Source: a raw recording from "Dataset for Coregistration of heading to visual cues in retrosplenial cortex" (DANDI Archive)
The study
The authors image calcium activity in retrosplenial cortex of awake head-fixed mice inside an air-floated circular chamber with visual cues on its wall. A motor turns the chamber and the mouse walks along with the floor, so its heading relative to the cues changed while its head stays still. The study asks how this region aligns the sense of heading with visual landmarks.

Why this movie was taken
It is one of many recordings across mice and sessions, not chosen for what it shows, and may be uneventful. Male mouse SKKS100 (Slc17a7-Cre, TITL-GCaMP6s) expresses GCaMP6s in excitatory neurons; cell bodies and neuropil are imaged by two-photon at 920 nm through a cranial window. One grey panel, brighter when calcium rises. The chamber is still at 0-3.8 s, then turns at about 20 degrees/s to the end (53.7 s), returning to the starting heading at 22.5 and 40.8 s. Whether the lights were on is not recorded. 180 frames, 0.3 s apart, each averaging 3 raw frames; 1.82 µm pixels (2x2 binned), field about 690 µm; light smoothing, fixed contrast. Motion and bleaching are uncorrected; this is an excerpt of a longer recording, and brief events may be blurred.

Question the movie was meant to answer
Does the activity of individual neurons or the neuropil change when the chamber turns, and does any activity depend on heading?

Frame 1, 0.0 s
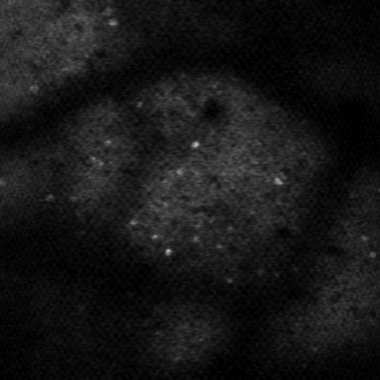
This is a patch of retrosplenial cortex in which excitatory neurons carry GCaMP6s. Their cell bodies sit in neuropil, the mesh of dendrites and axons whose pooled calcium gives the diffuse glow. When a neuron fires, calcium enters through voltage-gated channels and GCaMP6s brightens, then fades over a second or more, so the signal is a slow record of spiking. The broad dark bands that divide the tissue are probably shadows of large surface vessels, which absorb light; the round dark gap within the central island may be a vessel running down into the cortex.

In other work, retrosplenial neurons combine head-direction input from the anterior thalamus with visual input, and some fire only at certain headings. Turning the chamber will move the cues around a fixed head. With the head still, the semicircular canals should report little rotation, leaving vision and walking as the likely cues to turning.

The chamber is now still. Most neurons blend into moderately bright neuropil, as expected of sparse firing, while a few compact spots about the size of cell bodies stand out. These may be active neurons, or cells with high resting calcium or abundant indicator; one frame cannot separate these. This is the stationary baseline.

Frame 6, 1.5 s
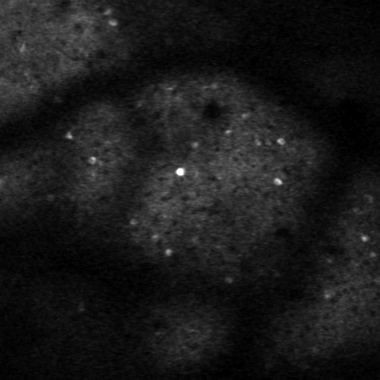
Excitatory neurons are firing on their own schedules while the chamber is still. One near the middle of the central island, barely above the neuropil at first, is clearly brighter by 0.3 s and close to the display ceiling from 0.9 s. A climb over several frames is what GCaMP6s gives when a burst or sustained train of spikes adds calcium faster than it is cleared, although saturation hides any later rise. Its neighbour, about 50 µm away, fades over the same period, probably as calcium from earlier firing is pumped out. At least these two spots are therefore changing activity, not merely heavily labelled.

From about 0.9 s, several scattered neurons also brighten, including cells on both sides of the central island, and the neuropil rises by about an eighth. They may share an input, perhaps linked to movement or arousal; a slight shift in focus could contribute. None of this can be a response to rotation, so later changes must be judged against this spontaneous activity.

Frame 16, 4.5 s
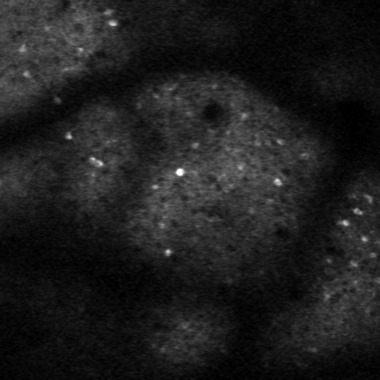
Excitatory activity first changes hands while the chamber is still, and then jumps across the whole field just after it starts to move. In the patch across the vessel shadow to the right of the central island, one neuron brightens by 2.1 s, a neighbour follows from 2.4 s, and both are clear by 3.0 s. Two cells on the island's right side emerge by 3.6 s. None of these onsets can be caused by rotation; local connections or a shared arousal or movement input could link them. Other cells dim meanwhile, so activity is being redistributed.

At 4.5 s, about 0.6 s into the turn and only some 10 degrees from the start, the neuropil steps up by about 12% in one frame, to its highest level so far. A cell touching an already bright one left of the island appears, an upper-left neuron switches on, and an island neuron that had dimmed begins to recover. So abrupt a rise, with so little change of heading, fits a response to the moving cues, the start of walking or arousal better than a heading signal. A jolt of the tissue could add to it; the saturated central neuron shows no readable response.

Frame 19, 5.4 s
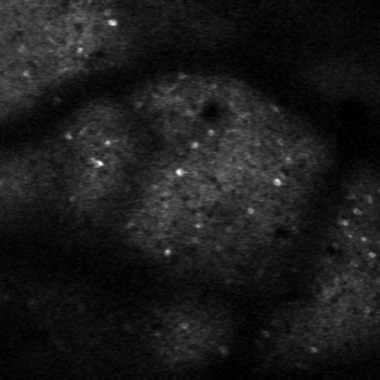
Excitatory activity is reshuffled across the field in the second after the turn begins, the largest change so far. Around 4.5-4.8 s, 17 of 90 cell-sized spots brighten, against 12 at the busiest moment of the still period, and about a dozen fade soon after. In the central island, a neuron just below the round vessel gap emerges from 4.8 s, its neighbour brightens until 5.1 s and then begins to fade, and two lower cells become distinct by 5.4 s. A cell above the bright pair left of the island also emerges. Several others fade, including two bright neurons in the patch right of the island. The neuropil holds its crest at 4.8 s and is back near its still level by 5.4 s.

The central neuron has dimmed enough to leave saturation, probably because its firing has slowed and calcium is being cleared.

The chamber has turned only about 27 degrees, so the start of visual motion, walking or arousal explains this brief surge better than heading. In other work, retrosplenial neurons respond to a visual surround rotating about a still mouse (PMC8823706). Nearby cells change in opposite directions, which argues against focus alone, although a slight axial jolt at the start of movement could add some of the fainter swaps.

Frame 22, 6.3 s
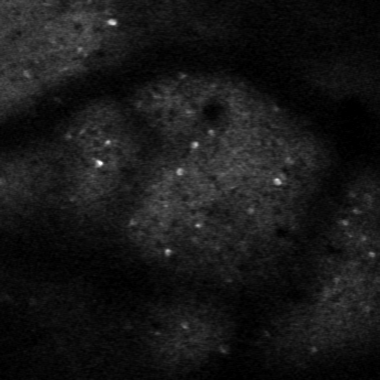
The surge that followed the start of the turn is ending: more neurons are fading than lighting up, and the neuropil falls by about 12% as the turn goes from about 27 to 44 degrees, to below its still level. The central neuron keeps dimming, fastest just after 5.4 s, and is now a dull disc with a paler rim. This slow decline fits calcium being cleared after a train of spikes ends; the rim probably reflects GCaMP6s being largely excluded from the nucleus. The cell touching the bright one left of the island also fades, as do a neuron farther left and several in the patch across the right-hand vessel shadow.

Against this trend, the neuron between the central cell and the vessel gap brightens again, peaking around 6.0 s, probably from renewed firing. Nearby cells can thus move in opposite directions, which argues against focus alone, although a slight shift could exaggerate the fading. The central neuron was already active before rotation, so its decline cannot yet be assigned to heading.

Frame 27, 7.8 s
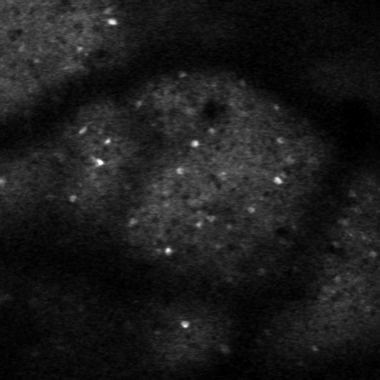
Activity spreads to more neurons as the turn goes from about 44 to 74 degrees, reversing the recent thinning, and the neuropil recovers by about 14%. The central neuron brightens again from 6.6 s, peaks around 6.9-7.2 s and fades by 7.8 s, so its earlier decline was a pause between bouts of firing rather than a lasting shutdown. From 7.2 s, a neuron in the patch below the island brightens sharply and stays bright, probably from sustained spiking. An elongated cell left of the island and one on the island's right side also emerge, followed by a lower-left cell that is clear by 7.8 s. Meanwhile, several cells across the right-hand vessel shadow keep fading.

Two bright cells, one left of the island and one on its right, dim together around 6.9 s and then recover, which may reflect a brief tissue shift; the central neuron's opposite change is harder to explain that way. The clustered onsets, joined by the neuropil, fit a shared arousal or walking input at least as well as heading, and the central neuron's repeated bouts across different headings argue against one narrow preferred heading.

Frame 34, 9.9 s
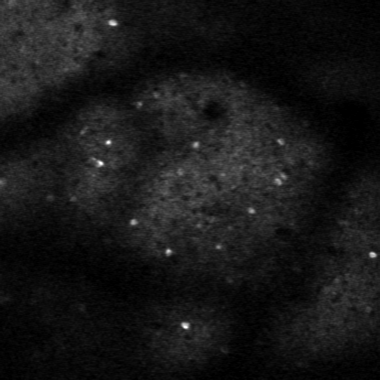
A small group of neurons fires almost together as the turn passes about 80 degrees, and then activity thins again. Between 7.8 and 8.4 s, two cells in the lower right of the island and one across the right-hand vessel shadow brighten sharply. The two island cells fade over the next second or more, as expected when GCaMP6s follows a brief burst, while the third stays bright, so its firing probably continues. A neuron at the island's lower-left edge rises more slowly, and one left of the island gains brightness and holds it.

The central neuron, its neighbour toward the vessel gap and the elongated cell on the left all fade. On the island's right side, a bright cell dims while the cell touching it emerges, an exchange that a slight tissue shift could exaggerate. The neuropil crests at 8.1 s and then falls by more than a tenth, so the synchronous onsets ride on a brief field-wide rise.

The near-synchronous cells are candidates for heading tuning, but their timing at the neuropil crest makes a shared arousal or walking input at least as likely. The same heading returns near 27 and 45 s, which will test this.

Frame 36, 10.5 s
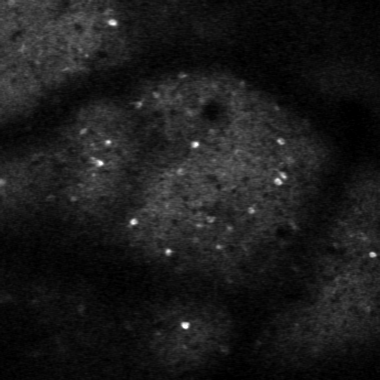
Several excitatory neurons raise their calcium together as the turn goes from about 115 to 127 degrees, and the neuropil climbs by about 12% with them. The neuron between the central cell and the vessel gap brightens at 10.2 s and again by 10.5 s, so it has probably begun another bout of firing; the central cell stays a dim ring. Both touching cells on the island's right side now rise together, so their earlier exchange was not a fixed alternation. The cell at the island's lower-left edge brightens mainly in the last frame, and one low in the island emerges from 10.2 s. A bright neuron left of the island fades, while the elongated cell beside it recovers.

A rise shared by neuropil and scattered cells fits a brief common drive. Some of it may be a small focus change: by 10.5 s, fine processes and new dark spots appear in the upper-left patch, and faint cells surface along the island's upper edge. The repeated bouts again argue against a single narrow preferred heading for the neuron near the vessel gap.

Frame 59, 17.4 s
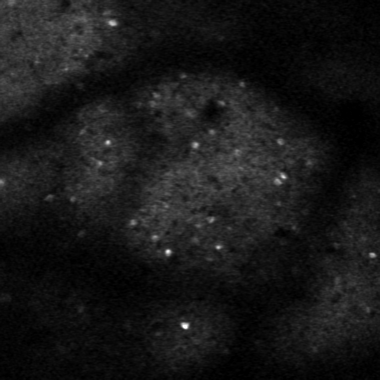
Activity passes gradually to a different set of excitatory neurons as the turn goes from about 127 to 261 degrees, with no lasting trend in the neuropil apart from crests of about a tenth near 13.2 and 16.5 s. The central neuron sinks into the neuropil by about 12.9 s and stays there. The cell at the island's lower-left edge dims over several seconds, too slowly for GCaMP6s decay after one burst, so its firing probably tapers. The lower bright cell left of the island holds until 15.0 s, then fades. Of the touching pair on the island's right, the upper cell brightens from about 13 s and stays bright while the lower one declines, so near neighbours can follow separate firing.

Meanwhile, a pair near the island's upper-left edge, a cell on its far right and one farther left become distinct by 15.0 s, followed by two low in the island by 17.4 s. The neuron near the vessel gap dims, recovers around 16.2 s and dims again, while the cell below the island stays saturated.

The central neuron's long quiet could mean a broad preference for earlier headings, or simply a pause; the next pass from 22.5 s can test this. Small focus shifts may contribute to the fainter exchanges.

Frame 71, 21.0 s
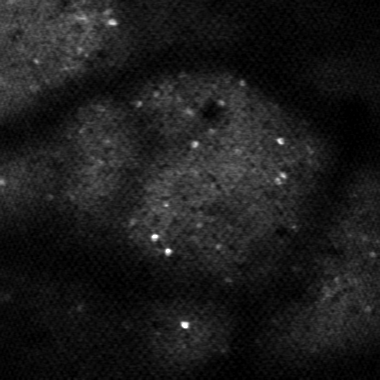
One excitatory neuron switches into strong, sustained firing while others fall quiet, as the turn goes from about 265 to 330 degrees. Low on the island's left side, a neuron that was modest at 17.4 s is near saturation by 18.0 s and stays there through 21.0 s. GCaMP6s would visibly decay after one short burst, so repeated spiking probably keeps its calcium high. Its already bright neighbour holds steady.

The two bright cells left of the island fade from 18.6 s and are almost lost in the neuropil by 21.0 s. A cell across the right-hand vessel shadow and two low in the island also dim. On the island's right side, three cells weaken near 19.8 s and recover, which may be a brief tissue shift, although the uppermost ends brighter than before.

The neuropil shows no sustained change. The new neuron is a useful candidate for heading tuning: its onset at about 275 degrees should recur near 37 s if heading drives it, but a single bout could equally be spontaneous.

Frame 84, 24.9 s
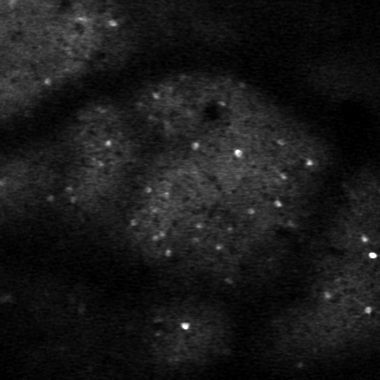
Excitatory activity changes hands abruptly as the chamber passes its starting heading. Around 22.5-23.1 s, 17 of 90 cell-sized spots brighten and only two fade, among cells left of the island, low in it and across the right-hand vessel shadow, with a brief neuropil rise of about 10%. Near the island's middle, a neuron begins earlier, climbing from 21.6 s, at about 343 degrees, to saturation by 23.7 s, and stays bright, as expected of sustained firing. It lies about 110 µm from the cell that was bright at the start, which stays lost in the neuropil, so the central neuron does not repeat its early bouts on this return.

Across the right-hand vessel shadow, one cell is saturated and several others are distinct by 23.7 s; one of these was also active before the turn, a loose match for this heading. The low-left neuron and its neighbour fade after 22.2 s as calcium clears, ending the bout that began near 275 degrees.

The shared timing could mark the returning view of the cues, but arousal or walking would also recruit cells together. Finer dark spots in the upper-left patch and a tissue shift of about 2 µm at 22.8 s suggest that focus explains some of the fainter cells, but not the mid-island neuron's earlier climb.

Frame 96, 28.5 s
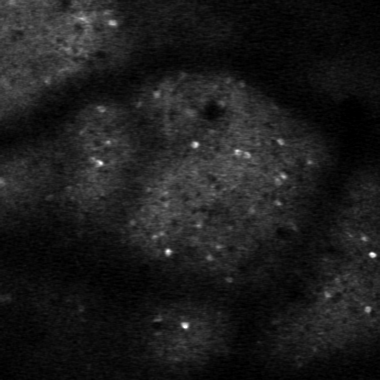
Excitatory firing thins and shifts to another subset as the turn goes from about 50 to 120 degrees. The mid-island neuron fades gradually from 25.5 s, probably as its firing tapers, and a ring-shaped cell touching it emerges at 27.6 s. In the island's upper right, one neuron brightens only from about 25.5 to 26.7 s, as expected of a brief burst. Low on the island's left, the lower-right cell of the pair that was bright at 21 s recovers and stays bright.

The second pass gives little support for heading tuning. The lower-right pair that fired together near 80-90 degrees shows no comparable burst around 27 s, and the cell at the island's lower-left edge, which brightened over these headings before, stays dim. Two other sites repeat loosely: the lower cell left of the island strengthens sharply at 28.5 s, and the touching cells on the island's right are again both visible by 27.6 s. Two passes could still coincide by chance.

The neuropil has no steady trend but swings by up to a sixth between frames late in the interval, so quickly that slight tissue movement probably adds to calcium. A new dark spot in the island's lower right also hints at a focus shift, which could help reveal the ring-shaped cell.

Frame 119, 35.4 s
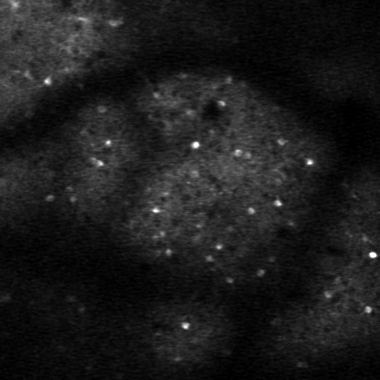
A scattered group of excitatory neurons switches on together at 30.9-32.1 s as the turn goes from about 120 to 255 degrees. At the island's far right and at the edge of the upper-left patch, about 500 µm apart, two neurons light up sharply; cells on the island's right and lower right, low on its left, left of it and across the right-hand vessel shadow join within about a second. The neuropil crests with them, about a tenth above its usual level, and settles by 33 s. So wide and synchronous a recruitment is what a shared arousal, walking or long-range input would give. The two sharp risers stay bright, as expected of sustained spiking; a process from the first is faintly visible.

The ring-shaped cell touching the mid-island neuron brightens by 29.7 s and weakens after 31 s, so it probably fires rather than merely coming into focus. The bright low-left cell and the touching pair on the island's right then fade.

The far-right neuron also became distinct near 180 degrees on the first pass, close to this onset, which would suit heading tuning. But it and the upper-left neuron also brightened together near 23-24 s, around 10-30 degrees, which argues against a single preferred heading. A small tissue shift accompanies the crest, so focus may add faint cells. The candidate for 275 degrees is still to be tested.

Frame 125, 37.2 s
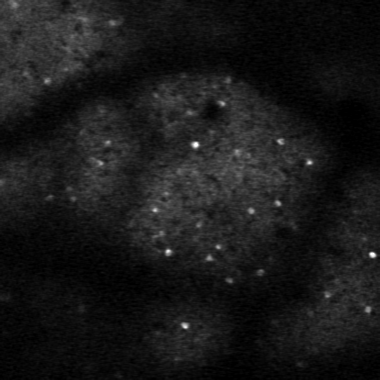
The heading candidate fails its first test: the low-left neuron that switched on near 275 degrees on the first pass stays dim as the turn crosses that heading again near 36.5 s. Its neighbour about 36 µm away brightens instead, clearer from 36.0 s and bright by 36.6-37.2 s, as GCaMP6s gives if spiking continues. That neighbour was already bright through much of the first pass, before 275 degrees, and again before about 32 s, so this looks like one more of its bouts rather than a response to one heading. A third low-left cell, bright at 35.4 s, fades slowly.

Elsewhere, firing probably declines. The two bright cells left of the island fade over the interval, loosely repeating their earlier fade near this heading, and the ring-shaped cell near the island's middle and the cell at the upper-left patch's edge also dim. A dark spot in the island's lower right, prominent by 37.2 s, suggests a small focus shift that may exaggerate this fading. It explains the neighbour's rise less easily, because nearby cells hold or dim. The saturated neuron below the vessel gap stays bright, and the neuropil fluctuates with at most a slight fall.

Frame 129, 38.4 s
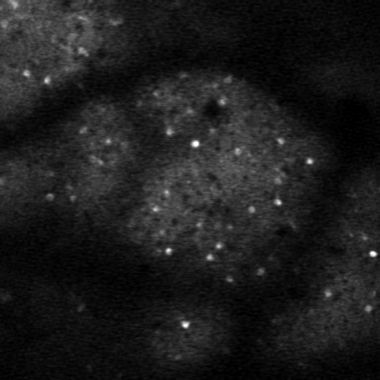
Excitatory activity broadens as the turn goes from about 290 to 310 degrees, after the recent decline, and the neuropil rises by about a tenth and holds from 38.1 s. Two neurons in the upper-left patch become distinct together by 37.5 s and stay bright, perhaps through a shared input. Above and left of the saturated neuron in the island, another cell is faint at 37.5-37.8 s but clear by 38.1 s, a stepwise rise that fits new spiking. A ring-shaped cell on the island's right and one at the upper left of the neighbouring patch also emerge, while the lower bright cell in that patch continues to fade.

Low on the island's left, the neuron that rose near 36 s stops rising and the cell above it holds. The cell that switched on near 275 degrees on the first pass remains dim through headings where it was then near saturation, so its single long bout was probably not set by heading alone.

Tissue movement complicates the picture: many cells shift and dim together at 37.8 s, then small dark spots sharpen. A focus change may reveal some faint cells, especially the ring-shaped one, and could lift the neuropil too, but a rise across patches also fits a broader drive.

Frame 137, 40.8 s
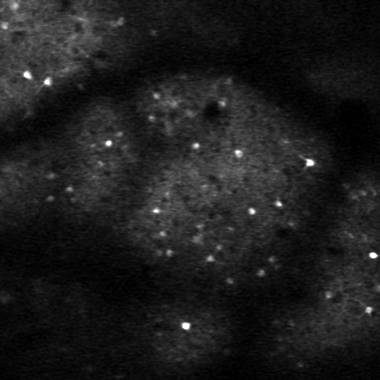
Excitatory firing strengthens across the field as the chamber completes its second turn, covering about 310 to 360 degrees. Around 39.0-39.6 s, 18 of 90 cell-sized spots brighten while seven or eight fade. The upper-left pair, the far-right neuron, the upper cell left of the island, one across the right-hand vessel shadow and two on the island's right all become bright together, and the neuropil stays about a tenth above its level at 37 s. So distributed a rise suggests a shared input, such as walking or arousal.

Near the island's middle, another neuron brightens by 39.9 s, at about 340 degrees, and stays bright. It is the mid-island neuron that began climbing at about this heading on the previous turn, a match that favours heading tuning, though two bouts could coincide.

The saturated neuron below the vessel gap dims gradually, probably as its firing slows, and the cell just above and left of it fades by 39.3 s, as after a brief burst. The low-left group splits: the upper cell brightens while another, at the lower edge, weakens.

A process appears beside the far-right neuron from 39.3 s. Calcium may fill that dendrite, but fine processes also emerge in two other patches and cells shift slightly, so focus probably contributes.

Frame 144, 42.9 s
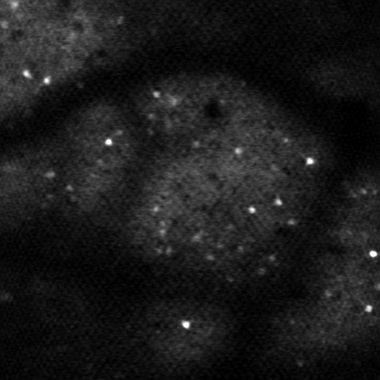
Excitatory firing thins as the third pass begins, from the starting heading to about 42 degrees, and the neuropil eases back by several per cent. Low on the island's left side, the upper bright neuron fades gradually through 42.9 s, as calcium clears after firing slows. It lies about 50 µm from the cell whose bout began near 275 degrees on the first pass and ended near the starting heading, so this fade is not a repeat of that bout.

The mid-island neuron's candidacy weakens. It dims to about half by 42.3 s and only partly recovers, whereas over these headings on the second pass it climbed to saturation. The bright cell below the vessel gap fades alongside it, after a bout lasting many seconds.

On the island's right, two bright neurons hold, and a cell below them becomes clearer from 41.1 s, so the decline is selective. The tissue also shifts slightly, and the far-right neuron's process has nearly vanished by 42.9 s while its cell body stays bright, so a focus change probably contributes to some fading.

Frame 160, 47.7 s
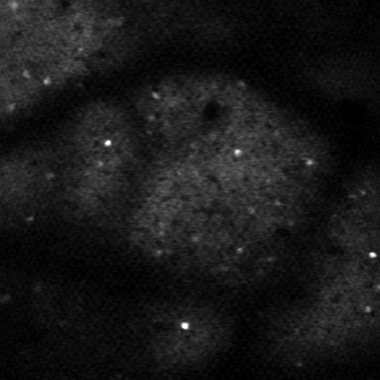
Excitatory firing becomes sparser as the third pass goes from about 42 to 136 degrees, with the neuropil nearly level. On the island's right side, two bright neurons dim stepwise over almost five seconds, too slowly for GCaMP6s decay after one burst, so their firing probably tapers. The far-right neuron and the left cell of the upper-left pair also weaken. By contrast, the mid-island neuron fluctuates but ends brighter, and a faint elongated cell below the vessel gap appears only from about 45.3 to 46.8 s.

The third pass weakens several heading candidates. Near 45 s, no lower-right pair fires together as on the first pass, and neither the low-left-edge cell nor the touching pair on the right shows a clear rise. The cell that switched on near 275 degrees on the first pass is quiet here, but it was also quiet at its candidate heading on the second, so its silence is no evidence for tuning. The bright cell above it sinks toward the neuropil too. Slight tissue movement could exaggerate some fading, but the neuron below the island and the upper one left of it stay bright.

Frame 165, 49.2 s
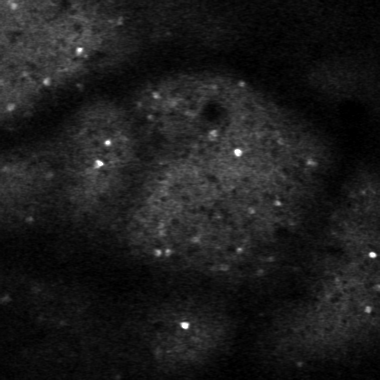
Several scattered excitatory neurons start firing within about half a second of each other as the turn goes from about 136 to 165 degrees, ending the recent decline, and the neuropil rises by about a tenth with them. Left of the island, the lower neuron begins to brighten at 48.3 s, is near saturation by 48.6 s and stays there, as expected of sustained spiking. A neuron in the upper-left patch follows the same course, while the mid-island neuron climbs to saturation. A dim cell below the vessel gap rises more slowly. The left cell was also bright at these headings on both earlier passes, which keeps it a candidate for broad tuning, but the clustered onsets could equally reflect arousal or walking.

The mid-island neuron is now as bright as it was just after the starting heading on the second pass, so it has no single narrow preference. Low on the island's left side, one neuron strengthens and its neighbour joins at 49.2 s; neither is the cell that switched on near 275 degrees, which stays dim. The far-right neuron dims, so focus may contribute slightly, but hardly explains the sharp, lasting rises.

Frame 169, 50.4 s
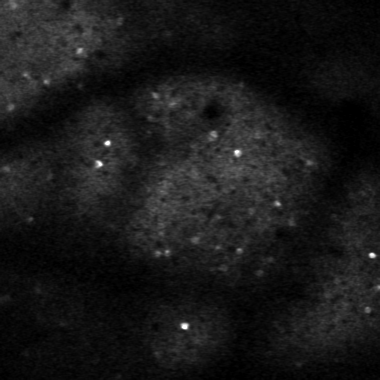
Excitatory firing settles back after the clustered onsets as the turn goes from about 165 to 189 degrees. The neuron in the upper-left patch that had just saturated fades steadily, and the mid-island neuron softens more slightly. Loss over about a second fits GCaMP6s reporting calcium clearance once firing slows. Both cells left of the island stay bright, so their spiking probably continues; the lower one also held through these headings on the first two passes. Low on the island's left side, the pair weakens a little.

This stretch also tests the second-pass onsets near 165-183 degrees, and they do not recur: the far-right neuron dims further, and no cell at the upper-left patch's edge lights up sharply. The far-right neuron brightened near 180 degrees on both earlier passes, so its failure here weighs against a stable heading preference. Several faint cells and the neuropil dim slightly while new dark spots appear in the upper-left patch, so a focus shift may exaggerate the decline.

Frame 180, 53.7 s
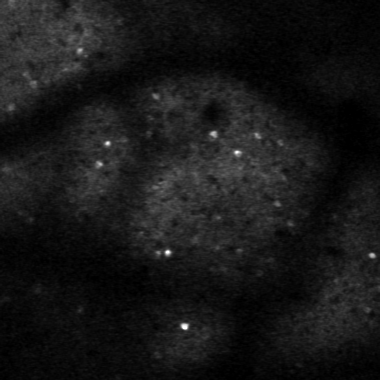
One excitatory neuron low on the island's left side climbs to strong firing as the turn goes from about 189 to 254 degrees. The right cell of the low-left pair begins to brighten by 51.0 s, is near saturation by 52.2 s and stays bright, as expected of repeated spiking, while its partner stays dim. It is the cell that was bright when the recording began and in several later bouts at different headings, so heading alone does not set its firing. The neuron that switched on near 275 degrees on the first pass stays quiet, and the recording ends before that heading returns.

The neuron below the vessel gap also strengthens, and two cells to its right emerge by 52.5-53.1 s. The lower cell left of the island weakens by 53.7 s, loosely resembling its earlier declines. A neuron in the upper-left patch brightens until about 52.2 s, then fades, but a fine process appears with it, so focus may contribute.

Individual neurons thus change throughout, also before rotation, with neuropil swings of about a tenth accompanying the larger clusters. Across these three passes, broad heading tuning remains possible for a few cells but unproven.

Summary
Retrosplenial excitatory neurons fire in bouts lasting from about a second to many seconds, which GCaMP6s reports as a slow rise and decay of calcium. Cells exchanged activity before rotation (0-3.8 s) and throughout three passes. The largest reshuffling followed the start of the turn: at 4.5-5.1 s, 17 of 90 cell-sized spots brightened, about a dozen then faded, and the neuropil rose about 14% above its still level, returning by 5.4 s. Other clusters came near 7.5-8.4, 22.5-23.1, 31-32, 39 and 48.5 s, each with a neuropil crest of roughly a tenth; the neuropil otherwise kept no lasting trend. Fine tissue structure drifts slowly through the recording, so focus contributes to some long fades.

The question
The movie answers it partly. Activity does change when the chamber starts: neurons are recruited and the neuropil briefly rises. Another clip of this mouse, starting at a different heading, shows the same (about 14%), as does one of another mouse; three clips from two further mice do not. Moving cues, walking or arousal could drive it; heading has barely changed.

Heading dependence is not established. Across the population, activity on the second pass resembles the first no better than when the headings are deliberately mismatched. That comparison would have revealed tuning in about a fifth of cells, but not in a tenth. The low-left neuron that switched on at 18 s, near 275 degrees, stayed dim at that heading near 36.5 s; its neighbour 36 µm away rose instead. The mid-island neuron began climbing near 340 degrees on two turns, but was also bright at about 150-250 degrees on the third. The lower cell left of the island was bright at about 150-205 degrees on all three passes, yet its onsets came at about 10, 115 and 148 degrees, so any tuning is broad.

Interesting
1. The neuron below the island switched on near 7.2 s and never returned to baseline. It may fire persistently during turning or walking, or be unhealthy and calcium-loaded; focus drift is possible. Confidence is high that its signal lasts, low on why. Repeated stop-start trials and checking for a filled nucleus would help.

2. Two neurons about 500 µm apart, at the island's far right and the upper-left patch's edge, rose together near 23, 31 and 39 s and were both gone by 53.7 s; few pairs were so closely matched. These onsets fall at very different headings, so a shared long-range or arousal input is likelier than common heading tuning, though shared focus shifts could inflate the match. Confidence is moderate; correlating motion-corrected traces with pupil and walking would test it.

3. Processes appear beside both neurons at 40.8 s, and a thin loop beside a cell across the right-hand vessel shadow. Dendrites may fill with calcium during strong firing, but focus could reveal them. Confidence is low; fast volumetric imaging with a calcium-independent red label would separate these.

